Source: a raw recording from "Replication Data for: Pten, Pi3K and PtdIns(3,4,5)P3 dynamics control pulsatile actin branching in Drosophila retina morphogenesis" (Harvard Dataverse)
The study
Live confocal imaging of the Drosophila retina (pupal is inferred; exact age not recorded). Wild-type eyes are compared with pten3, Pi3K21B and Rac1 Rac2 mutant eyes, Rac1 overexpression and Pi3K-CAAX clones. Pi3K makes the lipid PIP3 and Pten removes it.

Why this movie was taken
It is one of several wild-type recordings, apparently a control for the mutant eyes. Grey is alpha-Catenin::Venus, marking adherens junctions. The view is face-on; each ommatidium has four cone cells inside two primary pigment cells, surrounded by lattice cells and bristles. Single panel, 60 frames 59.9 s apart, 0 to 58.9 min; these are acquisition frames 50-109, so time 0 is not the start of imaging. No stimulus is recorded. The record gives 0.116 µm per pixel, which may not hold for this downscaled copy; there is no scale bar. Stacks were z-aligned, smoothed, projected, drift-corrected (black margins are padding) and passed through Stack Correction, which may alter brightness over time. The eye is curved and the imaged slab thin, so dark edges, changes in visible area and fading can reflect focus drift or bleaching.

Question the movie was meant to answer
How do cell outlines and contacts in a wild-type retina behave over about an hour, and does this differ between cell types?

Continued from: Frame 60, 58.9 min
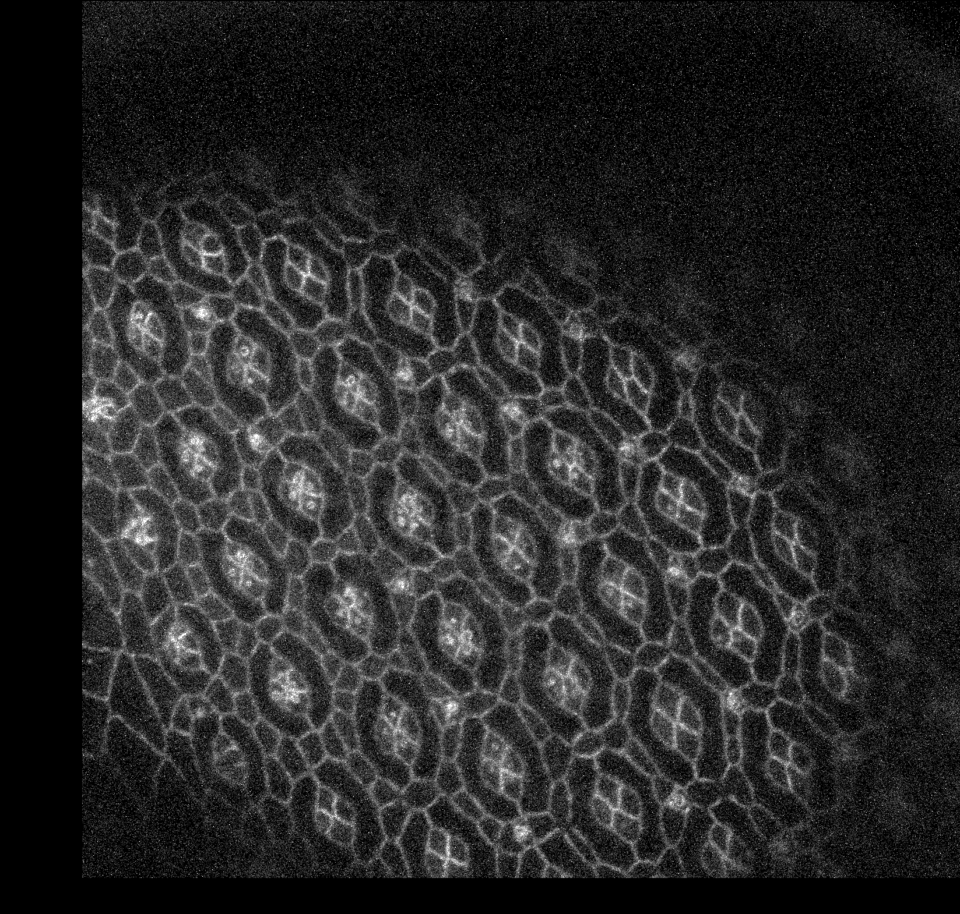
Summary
The pupal retina is an epithelium whose cells hold their shapes by balancing adhesion, actomyosin contraction and Rac-driven actin expansion. Alpha-Catenin::Venus marks the junctions on which these forces act, but the forces were not imaged.

From 0 to 58.9 minutes the ommatidia kept their pattern while the lattice between them was refined. Two lattice cells lost their apical surface: a triangular cell shrank from 0 minutes and its neighbours had sealed the site by about 18 to 19, and a four-sided cell lost its outline at about 26 to 27 and was sealed by about 35 to 36. One strip-shaped cell shrank to less than half its area, changed neighbours between about 24 and 35 minutes, and regrew end to end in a single file. A wedge-shaped cell near a bristle group lost a neighbour at about 20 minutes and regained it by about 58. This fits the known refinement of the pupal lattice by rearrangement and cell death, broadly 21 to 30 hours after pupariation (PMC2895643), but no death marker was imaged.

The large border cells, probably non-retinal, changed shape too, buckling and straightening between 9 and 15 minutes. Abrupt swaps between clumped quartets and clear crosses, as at 14 to 16 minutes, were probably focus shifts.

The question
This movie answers the question partly. Wild-type lattice contacts fluctuate over minutes and can also disappear, form and reverse: the lattice exchanges neighbours (about 20, 24 to 35 and 46 to 58 minutes) and loses cells (about 14 to 19 and 26 to 36 minutes). Primary pigment cells keep enclosing their quartets with smooth contours, and the cone-cell quartets that could be resolved keep their arrangement. Cell types therefore differ: lattice cells rearrange, whereas primary pigment and cone cells do not visibly do so.

The count of exchanges and losses is a minimum. Contact lengths were not measured systematically, focus shifts hide cone cells near the border, and the edge of the imaged field cuts off border cells later on. With no mutant shown here, the movie says nothing about Pi3K, Pten or Rac.

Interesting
1. Primary pigment cells have less diffuse alpha-Catenin signal inside their outlines than lattice cells, about 10 to 30% lower in the frames sampled (0, 15, 30.9, 46.9 and 58.9 minutes), from few pigment cells. Lattice cells may hold a larger cytoplasmic pool, but cell shape, depth or out-of-focus light could also explain it. I am fairly confident of the contrast and unsure of its cause. Intensity in unprojected stacks, with a free cytosolic fluorophore as reference, would test it.

2. Three lattice cells became very small, yet only two disappeared. The strip-shaped cell was as small at about 26 to 32 minutes as the four-sided cell was at 22, shortly before that cell vanished, but it regrew once it spanned two primary pigment cells. Apical size alone may not decide fate; pigment-cell contact or a prior death signal might. I am confident of the outcomes, with low confidence in the cause. A live caspase reporter with tracking of every contact would test this.

3. One neighbour exchange reversed, whereas another persisted to the end. Exchanges may stay reversible until crowding or tension stabilises the new contact, but the reversal could also reflect ordinary fluctuation about a four-cell point. Confidence is moderate for the reversal and low for the reason. Imaging myosin II and branched actin at the same contacts, with laser cuts of single contacts, would test it.

